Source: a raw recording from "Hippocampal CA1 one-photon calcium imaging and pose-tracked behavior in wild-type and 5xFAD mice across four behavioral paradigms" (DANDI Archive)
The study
A collection of head-mounted miniscope recordings from dorsal hippocampal CA1 of freely moving mice in three open-field tasks and a contextual fear task, made for asking how CA1 cells represent place, movement, objects and context.

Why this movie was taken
One of 201 sessions, not chosen for what it shows. A wild-type male, 7 months old, explores a round 98 cm arena with black, white and striped floor sectors, a week after a session on a striped floor. CA1 is seen through a GRIN lens; GCaMP6s brightens as calcium rises in active neurons. Left: fluorescence, fixed contrast. Right: local dF/F above each pixel's 30th percentile, diffuse background removed, black 0 to white +34%; field-wide changes show only on the left. Clip: 59.43 s from 73 s into the session, 178 frames, each averaging 10 raw frames (about 0.33 s), motion corrected; 2.53 µm pixels; lossy compression. The mouse is not shown. Scored behaviour: speed 1-2 cm/s until 6 s, then mostly 5-22; by the wall 0-16.7, 21.6-37.0, 38.6-40.2 and 42.4-53.5 s, otherwise mostly centre; 13 rearing bouts between 0.1 and 48.7 s. No stimulus was given.

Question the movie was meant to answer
Which spots in the field change in fluorescence, when, and do changes accompany the mouse's movement, rearing or position?

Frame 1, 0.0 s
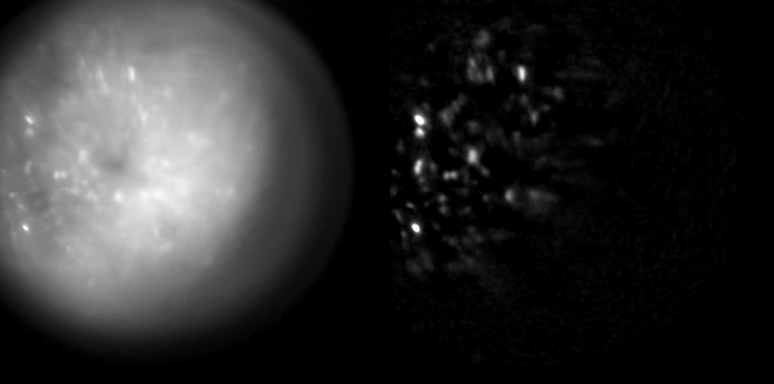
The CA1 pyramidal layer carries a sparse code: at any moment a minority of its densely packed excitatory cells fire, many of them place cells tuned to where the mouse is. Each burst of spikes opens voltage-gated calcium channels, and GCaMP6s reports the calcium entering the soma, rising over a few hundred milliseconds and fading over a second or more. A bright cell may therefore have fired a little earlier. The session tests whether these cells follow place, speed or rearing as a wild-type mouse explores an arena with three floor patterns.

Right now the mouse is nearly still beside the wall, about to be scored as rearing, yet CA1 is not silent. A handful of compact, soma-sized spots stand well above their own baselines, including two close neighbours and a separate, equally strong cell, among many weaker ones. In other work, resting CA1 fires in sharp-wave ripples that recruit groups of cells; place firing at this wall spot, or leftover calcium, would look the same in one frame. Resolved activity is confined to one side of the field. The rest glows diffusely, probably because its cells lie out of focus or are poorly labelled, so its lack of spots does not show that its neurons are quiet.

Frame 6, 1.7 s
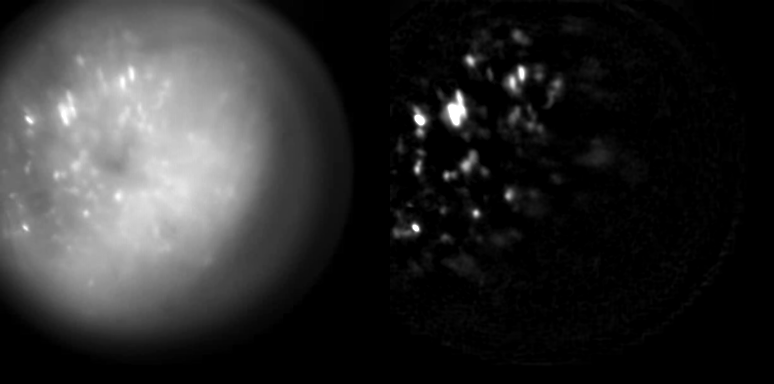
A new group of CA1 cells is joining the active set while the mouse stays almost still by the wall, in a posture scored as rearing from 0.1 s. Just inward of the bright pair, a faint patch gains a narrow neighbour by 1.0 s, brightens sharply at 1.3 s and is the strongest signal in the field by 1.7 s, also clear in the raw fluorescence. Its size and separate peaks suggest several packed somata plus out-of-focus glow. The climb spans several frames, so these cells probably kept spiking, rather than firing once in a brief ripple.

A cell beside the long-bright upper one starts slightly later, and a small one farther down appears around 1.0 s. Meanwhile the weaker member of the pair and a cell below it fade, as calcium clears after firing stops. The strongest earlier cells hold steady, perhaps through continued spikes.

With the mouse barely moving, a change of place is an unlikely cause. The onsets begin about a second into the rear, so they could belong to it: in rats, silencing dorsal hippocampus during rears impairs spatial memory (PMC10105745). Head orientation and resting network events remain possible.

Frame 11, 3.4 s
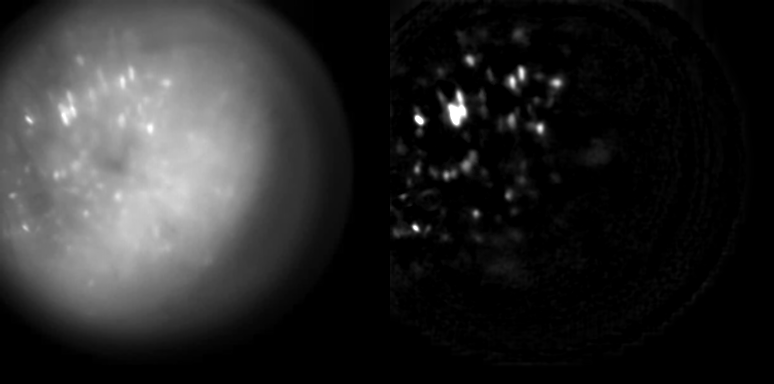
CA1's active set is turning over: one group reaches its peak while separate cells begin firing, with the mouse still nearly motionless and scored as rearing throughout. The clustered cells that had just joined hold near their peak from 2.0 to about 2.7 s, then lose only about a tenth of their local excess by 3.4 s, so some are probably still spiking. Their raw fluorescence dims sooner, but much of that belongs to the whole field, which falls about 8% between 1.7 and 3.4 s, out to the cell-free rim of the lens. Such a shared fall cannot be read as calcium leaving these cells. As the cluster's shared glow shrinks, separate narrow peaks emerge, supporting the idea of several packed somata.

Farther inward, a compact cell beyond the long-bright upper pair brightens further from 2.0 s and levels off by about 3.0 s. Another, nearer the central dark patch, climbs steadily and is still rising at 3.4 s; a weaker neighbour sharpens alongside it. The cell below the dark patch fades meanwhile.

These staggered onsets argue against one synchronous ripple, though a series of ripples remains possible, as do the rear itself or head-direction changes. A place sequence is unlikely without travel.

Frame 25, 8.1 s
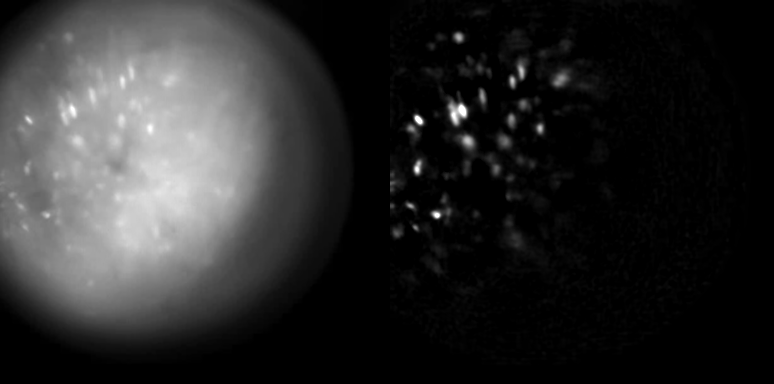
CA1's active set shifts further as the mouse goes from near-stillness to walking along the wall at about 6 s, but not in one step. While the mouse is still nearly motionless, a cell just inward of the bright cluster switches on by 4.0 s, peaks near 5.0 s and then decays. The cluster itself keeps losing calcium.

Around movement onset a cell near the lens edge, which was active at the start and had faded, jumps back between 5.7 and 6.7 s. One below it rises in two steps, at 5.7 and 6.7 s, as two bursts would produce. A second narrow soma in the cluster then overtakes its fading neighbour, and broader patches, probably deeper or out-of-focus cells, brighten by 8.1 s. The arc of weak cells fades meanwhile.

In other work, locomotion moves CA1 from ripples to theta-paced firing, where place cells dominate. Here, however, cells do not switch on more often at movement onset than while the mouse was still. Two rearing bouts, at 3.9-5.6 and 6.2-7.3 s, straddle the transition, and the edge cell's return overlaps the second, so walking, rearing and place cannot be separated. The lone long-bright cell persists through both states, so it is not simply tied to stillness.

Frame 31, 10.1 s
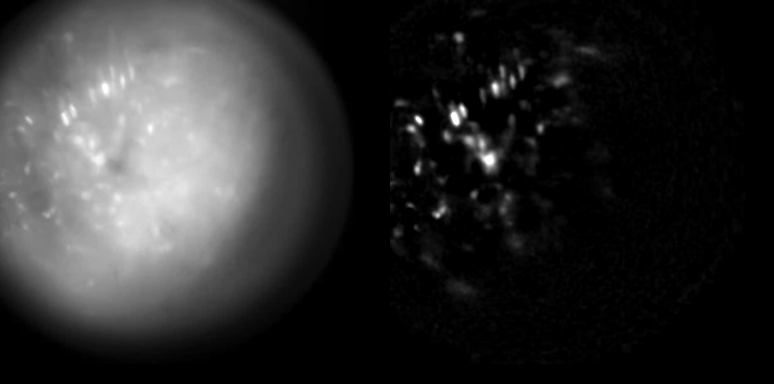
As the mouse walks along the wall, CA1 recruits new cells while others drop out, a turnover that fits passage through successive place fields. At about 6 cm/s it covers only some 12 cm here, enough to enter or leave a few fields, though speed or heading could also contribute. No rearing is scored between 7.3 and 11.2 s, so rearing does not explain these onsets.

Beside the central dark patch, a cell or tight group begins brightening at 8.1-8.4 s, climbs steeply to about 9.4 s and stays strong, also in raw fluorescence. A narrow neighbour follows by 9.7 s. In the upper row, a soma weak at 8.7 s is bright by 9.4 s, then a slimmer one emerges beside it. Within the bright cluster, the handover reverses: the second soma dims while its neighbour holds steady and regains the lead, suggesting independent firing rather than shared glow.

Broad patches beyond the dark patch fade, and the long-bright lone cell weakens. The faint streak along the dark patch may be a vessel edge shifting with tissue motion rather than calcium.

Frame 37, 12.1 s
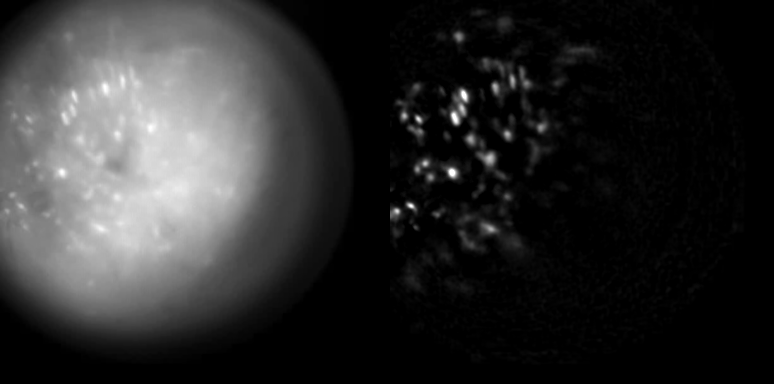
CA1 hands activity to a new set of cells as the mouse moves along the wall and briefly rears at 11.2-11.9 s, again mostly one cell at a time. A compact soma between the bright cluster and the lower cells is faint at 10.7 s, climbs to near its maximum by 11.8 s and stays strong, also in raw fluorescence. Such a climb implies a sustained burst, as expected inside a place field. A third narrow soma joins the bright pair on a similar schedule, and a cell near the lens edge appears at 11.1 s. All three begin before the scored rear, so the rear cannot have started them, although preparing for it might. By 12.1 s a small group beside the new soma and a patch farther down have joined.

Meanwhile the tight group beside the central dark patch loses calcium from about 10.4 s, and the leading upper-row soma dims. The bright pair's larger cell persists, so turnover is partial.

The whole field brightens slightly until the rear and drops about 2-3% as it ends, out to the cell-free rim, so posture may change the view of the tissue or its blood content as well as its firing. A shifting streak and ring around the dark patch fit vessel-edge motion, which may add to the weaker onsets but not to the strong soma's steady climb.

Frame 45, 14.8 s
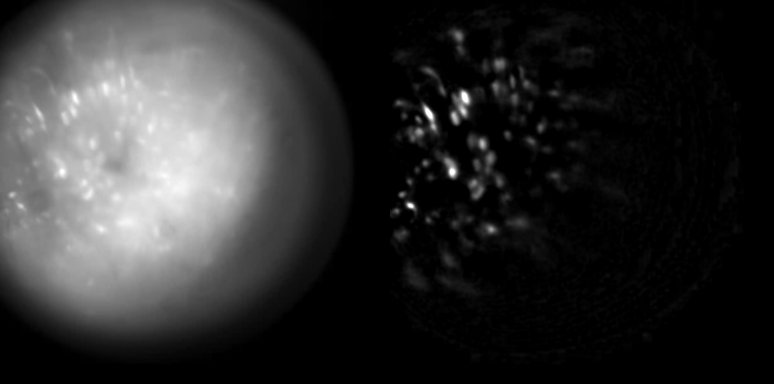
CA1 first continues its cell-by-cell turnover as the mouse moves along the wall, then shows a more collective change during a rearing bout at 14.1-15.0 s. The small group beside the strong lone soma peaks near 12.4 s and fades. A soma inward of the bright cluster emerges by 13.1 s, peaks around 13.4-13.8 s and then loses calcium, while the bright pair's newest member surges on a similar schedule. No rearing is scored while these cells climb, so place fields or heading are likelier.

By 14.4 s, just after the rear begins, two slender curved structures absent at 13.8 s have appeared outside the bright pair, also in raw fluorescence; one swells into a bright spindle by 14.8 s. Their shape suggests calcium in a soma and its dendrites, perhaps of an interneuron or an obliquely cut pyramidal cell. The whole field brightens by about 5%, and by as much at the cell-free rim of the lens, so local neuropil alone is a poor explanation; posture-related changes in blood volume, tissue position or light could contribute. The lone soma also elongates and rounded profiles appear together near the dark patch, while the imaged cells sit about 1 µm from their average position. The rear may thus have brought some structures into focus rather than made them fire.

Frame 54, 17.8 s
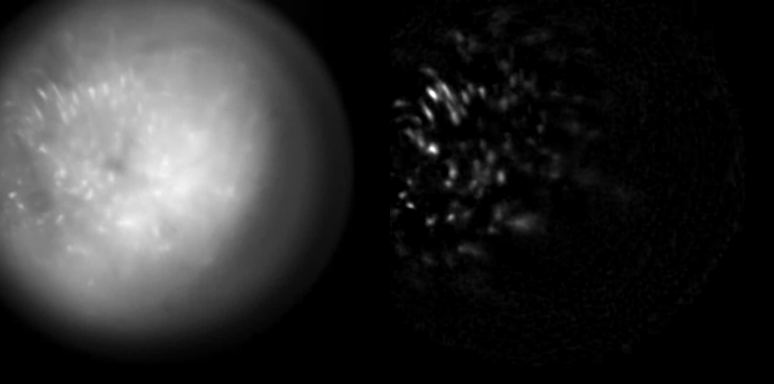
CA1's active set turns over again as the mouse rears at 16.1-17.4 s and leaves the wall at 16.7 s. The bright pair's leading cell, losing calcium since about 14 s, keeps fading. A spindle-shaped cell beside the earlier one is already strong by 16.1 s, as the rear begins and while the mouse is still at the wall. A compact soma between the spindles and the lone soma is absent at 16.1 s, weak at 16.5 s and among the strongest signals by 17.5 s. Another, near the fading ring, follows by 17.5 s. The lone soma dims meanwhile. The compact soma's whole climb lies inside the rearing bout and starts just before the wall is left, so rearing fits its timing at least as well as a place field away from the wall; heading or speed could also drive it, and one bout cannot decide.

Parallel slender profiles also appear by 16.8 s. Their shared slant weakens my earlier interneuron suggestion: aligned pyramidal somata and proximal dendrites, or stretching by the lens near its edge, now seem likelier. A focal shift as the mouse rears could also have revealed several together.

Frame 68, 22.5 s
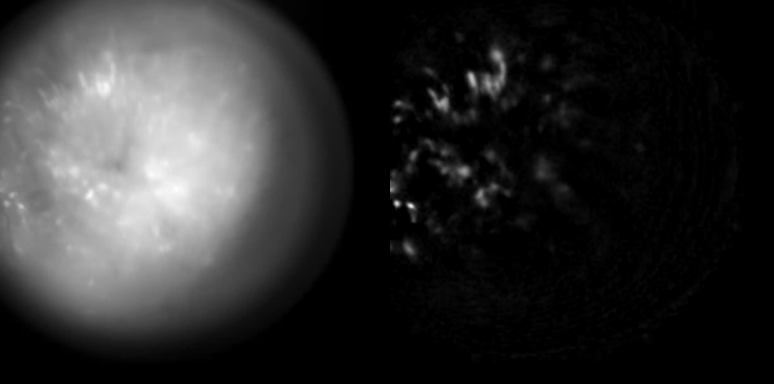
CA1 recruits a compact cluster while the mouse crosses the centre and rears at 17.8-19.4 s, then hands activity to other cells as it returns to the wall. Several packed somata next to the late-onset compact soma brighten by 18.5 s; one of them jumps from baseline to its peak between 18.1 and 18.8 s, also in raw fluorescence. The cluster peaks near 19 s and then loses calcium, while the spindles gradually dim. A cell closer to the dark patch leads by 20.8 s, with a small group beyond it. Such handover fits successive place fields, but the cluster's onset also falls inside the rear. Its march through adjacent tissue is probably incidental: in freely moving mice, neighbouring CA1 place cells have no more similar fields than distant ones (PMC12933062). Two cells near the lens edge, bright from 18.5-20.1 s, stay active after the wall is reached at 21.6 s, so central position alone does not explain them.

An upper-row soma is bright by 21.8 s, and a long hooked structure joins it by 22.5 s, during another rear scored from 21.0 s. The whole field brightens with it. A soma with a dendrite, or several adjoining cells, could produce the hook. The edge cells remain compact, arguing against whole-field motion blur, but not local deformation or a focal shift during the rear.

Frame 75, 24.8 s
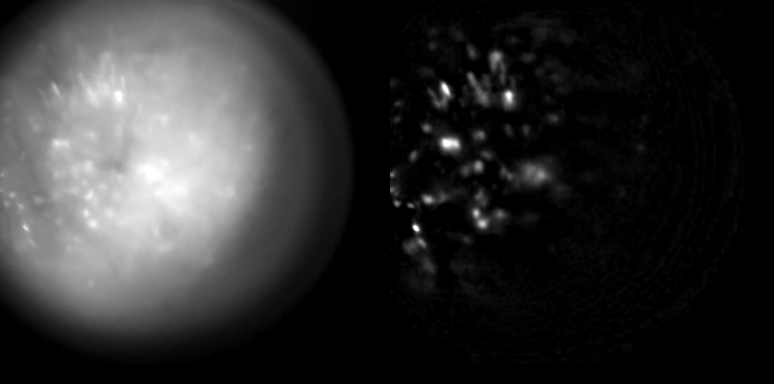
CA1 replaces much of its active set while the mouse stays beside the wall, at first cell by cell and then across the labelled field at once. A cell near the lens edge, at the site that was strong at the start of the movie, is bright by 23.5 s and stays strong as its two long-active neighbours dim. Between the upper row and the fading cluster, a two-lobed patch, probably two adjoining somata, is faint at 23.5 s. Between 24.2 and 24.8 s it climbs again together with a compact soma below the hook, a slender upper-row cell, a group below the dark patch and a broad glow beyond it, also in raw fluorescence. The active area almost doubles in a second. Such near-synchrony suggests shared excitatory drive more than several separate place fields. The mouse is running fast, about 20 cm/s, and no rearing is scored after 22.8 s, so neither a resting ripple nor a rear is a likely cause.

The hook's base fades while its far end persists, favouring several adjoining cells over one soma and dendrite. The whole raw field drops about 4-5% just as the rear ends at 22.8 s, then rises by a similar amount with the new burst. Central tissue also shifts by about 1 µm, which may add to the weaker onsets.

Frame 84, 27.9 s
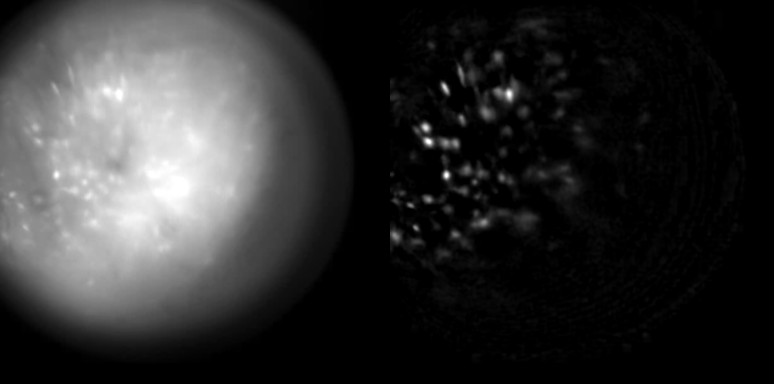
CA1 hands activity from one small group of cells to its close neighbours as the mouse continues along the wall. The two-lobed patch stays near its peak until about 26.2 s, then loses calcium; its lobes separate as their shared glow shrinks, supporting two adjoining somata. A soma beside them is already strong by 25.5 s and stays bright. Another between them is absent at 26.2 s, weak at 26.9 s and strong by 27.5 s, while a small soma nearer the lower cells climbs on a similar schedule. These staggered bursts fit successive place fields, with heading or speed as alternatives; no rearing is scored in this stretch.

In the upper row, the soma below the hook dims, then brightens again by 27.5 s, suggesting renewed spiking. The broad glow beyond the dark patch fades.

Many weak rounded profiles also sharpen around the dark patch from 25.5 s. The whole raw field is at its brightest by 27.9 s, with nearly the same proportional rise in cell-rich tissue, cell-free tissue and the lens rim. That uniformity points to something shared, such as blood volume, tissue position or light reaching the lens, or very widespread out-of-focus activity, rather than these cells' own neuropil. None of these readily explains neighbouring somata changing in opposite directions.

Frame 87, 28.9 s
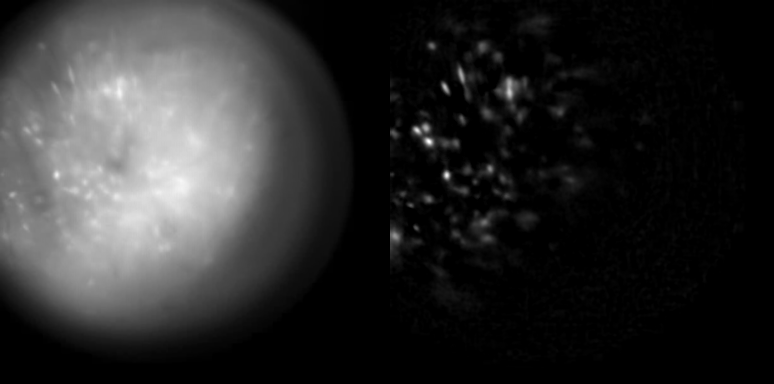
CA1's individual cells keep their own timing while the whole field dims sharply around them. The raw fluorescence that had been high since about 25 s falls by about 8% between 28.2 and 28.9 s, most of it within a third of a second. The fall is as large in cell-free tissue and at the lens rim as among the cells. A uniform step that fast is hard to produce by GCaMP6s calcium decaying in out-of-focus cells and neuropil; a change in tissue position, blood volume or light, for instance with a change of posture, seems likelier. Similar smaller steps came at the ends of rears near 12, 15 and 23 s, but no rear is scored here. Because the mouse remains by the wall, the fall does not reflect leaving it.

Several in-focus somata stay sharp through the step, which weakens a large focal shift as its cause. In the upper row, the compact soma below the hook loses calcium, leaving a slender profile above it more distinct by 28.5 s. Of the two spindles, one dims as its neighbour brightens. Small somata next to the dark patch become clearer by 28.5 s, perhaps partly because the glow has thinned, while the strong lone soma persists.

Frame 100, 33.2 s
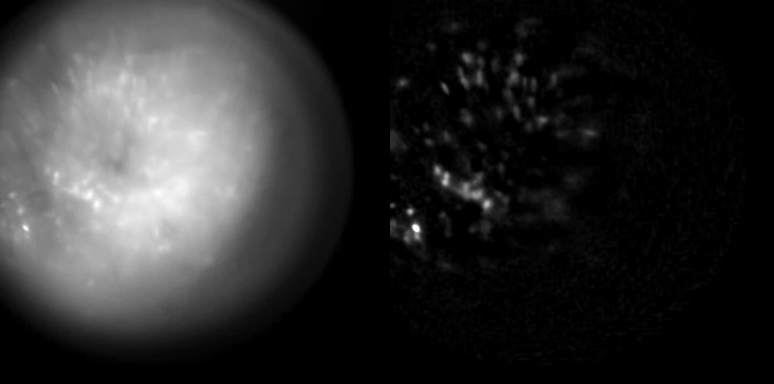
CA1 first hands activity over cell by cell as the mouse follows the wall, then recruits a whole row of cells almost together. A soma near the lens edge is strong by 29.5 s, peaks around 30.2 s and then decays gradually, while the packed group between the spindles and the lone soma steadily loses calcium. In the upper row, a second slender profile joins the first by 29.5 s, and both then dim. Beside the lone soma, a neighbour emerges by 30.9 s and overtakes it by 31.9 s, fitting sequential place fields, with heading or speed as alternatives; no rearing is scored here.

Between 32.6 and 33.2 s, a chain of adjoining somata lights up from that pair inward beneath the dark patch, while another edge cell becomes the strongest signal; both are clear in raw fluorescence. The edge cell is at the site that was strong at the start and again at 23.5 s, each time with the mouse by the wall, so it is a candidate for a wall-related field. The near-synchrony of the chain suggests shared excitatory drive or a brief population burst. Many upper-row profiles sharpen simultaneously, however, so a focal shift may contribute, though it less easily explains the intense edge cell.

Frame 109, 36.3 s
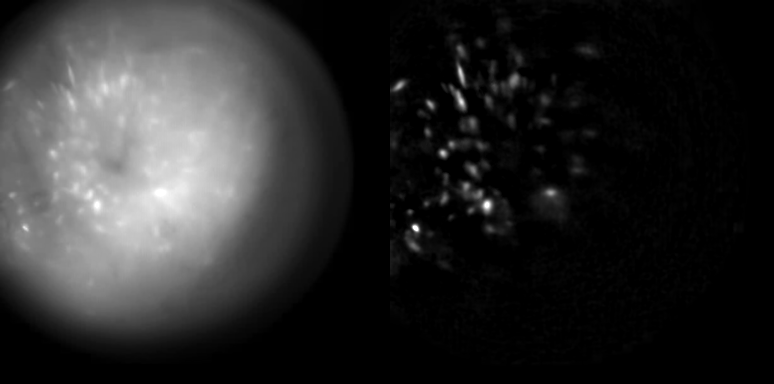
CA1's row of co-active cells breaks up into separate time courses, and a second group joins while the mouse stays by the wall and rears at 33.8-34.8 s. The outermost cells of the row lose calcium by 34.2 s, whereas the soma at its inner end climbs in a second step to about 35 s and stays strong. A shared onset followed by diverging decays suggests common drive that only some cells sustain with further spikes. A compact soma beyond the row is silent at 33.2 s, intense by 33.9 s and slowly dims afterward. It is at the site of the soma that jumped near 18.5 s in the central cluster, then also during a rear, so wall position cannot be what both bursts share.

From 34.6 s, as this rear ends, two slender spindles and several outer cells brighten together, also in raw fluorescence, while many upper-row profiles weaken and the whole field drops about 5%, rim included. This could be an ensemble switch, but the opposite regional changes and the shared step also fit tilt or a focal shift as the mouse comes down. Later onsets are more local: somata beside the compact cell appear by 35.3-35.6 s, and a focal peak grows within the broad glow beyond the dark patch until 36.3 s, probably a cell slightly out of focus.

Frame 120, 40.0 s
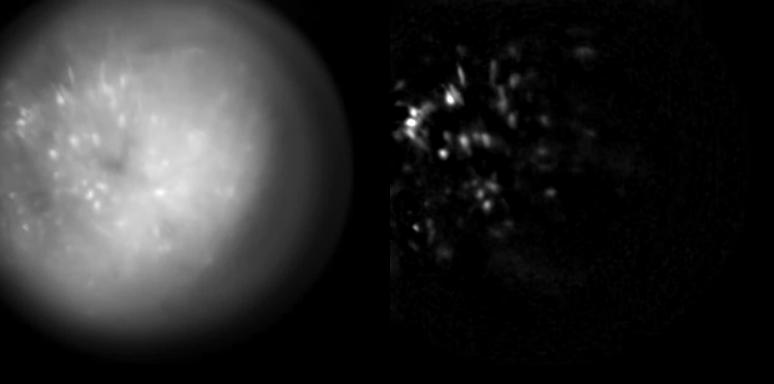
CA1 swaps one active set for another as the mouse leaves the wall at 37.0 s, rearing from 36.9 to 38.6 s, and returns at 38.6 s, but the swap does not follow those crossings neatly. The row's inner-end soma and the compact edge cell gradually lose calcium. The glow beyond the dark patch also fades, leaving a small peak that supports a separate cell within it.

An upper-row soma is bright by 36.9 s, just before the departure. The compact soma below the spindles, the one that fired at 33.6-34.2 s, doubles its signal between 37.3 and 37.9 s, and its inward neighbour climbs steeply out of a diffuse patch to a peak near 38.3 s, dimming by 39.3 s. Both surges lie inside the rearing bout. Because the compact soma's previous burst came by the wall, an off-wall field alone does not explain it; rearing is common to both.

Near the lens edge, a packed group strengthens from 37.6 s. One soma leads by 38.6 s and another overtakes it by 39.6-40.0 s, both visible in raw fluorescence, while a soma beside the spindles grows. Because this group starts before the return, wall contact did not trigger it. Successive place fields, heading or rearing remain possible, and the handover within the group is hard to explain by a focal shift alone.

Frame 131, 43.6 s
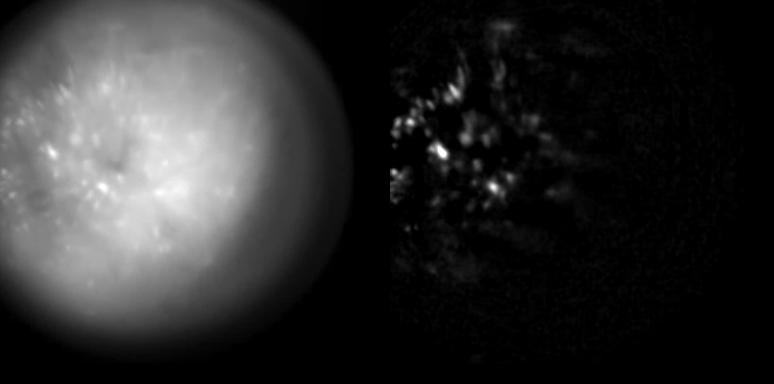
CA1 shifts its strongest activity from the packed group at the lens edge to a pair of cells farther inward as the mouse rears at 40.2-41.4 s and leaves the wall at 40.2 s. The compact soma below the spindles and its inward neighbour both surge between 40.6 and 41.3 s, also in raw fluorescence, while the edge group loses calcium. They are at the same sites as the pair that fired at 37.3-38.3 s, so two cells have repeated their joint recruitment. For the compact soma this is the fourth burst, after those near 18.5, 33.9 and 37.6 s; one came by the wall and three off it, but all began within a scored rear. It stayed silent in most other rears, so rearing may matter only with a particular place or heading.

By 41.6-42.3 s a smaller soma has joined right beside the compact one. The compact soma holds its level to 42.3 s, probably through continued spiking, then dims slowly after the wall is regained at 42.4 s, whereas the inward neighbour fades into a diffuse patch. One soma in the cluster below the dark patch then strengthens, leading its group by 43.0-43.6 s.

The whole field also brightens by 4-6% by 43.6 s, rim included, as many small edge profiles appear. A shared change in tissue position, blood volume or light fits this better than local neuropil.

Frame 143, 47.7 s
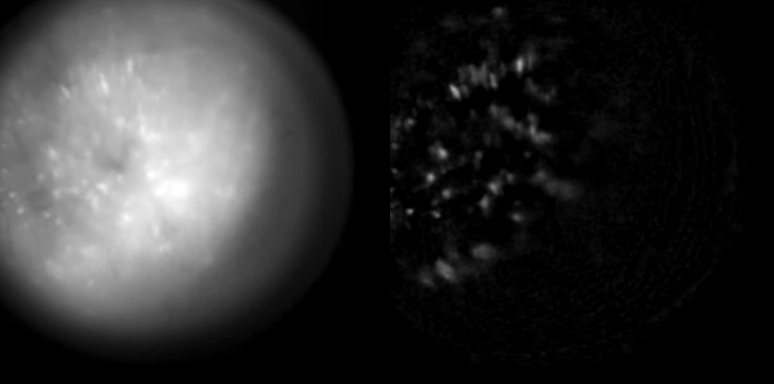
CA1 recruits cells right beside its leading soma during a rear, then spreads activity across many weaker ones as the mouse stays by the wall. The compact soma itself keeps losing calcium through 44.3 s and beyond. Slender profiles touching it and its small neighbour brighten instead at 44.0-44.3 s, so the bright spot lengthens and splits into streaks; these are probably adjoining cells or a dendrite. The rear is scored from 43.6 to 44.7 s, and unlike earlier rears it brings no new burst from the compact soma, so rearing alone is not enough to fire that cell.

A soma below it and two small round cells nearer the lens edge are strong by 45.0 s, then fade slowly. A spindle peaks around 45.7 s. In the cluster below the dark patch, the leading cell dims and its neighbour takes over by about 46.3 s. These later staggered changes fit place fields, with heading or speed as alternatives.

The whole field drops about 6% as the rear ends, then rises 6-9% by 47.7 s as another is scored from 47.2 s, each time out to the cell-free rim. Broad patches appear toward the lower margin and slender upper-row profiles regroup with that rise. Out-of-focus activity could contribute, but posture-linked tissue movement, blood volume or light fits the uniform change better.

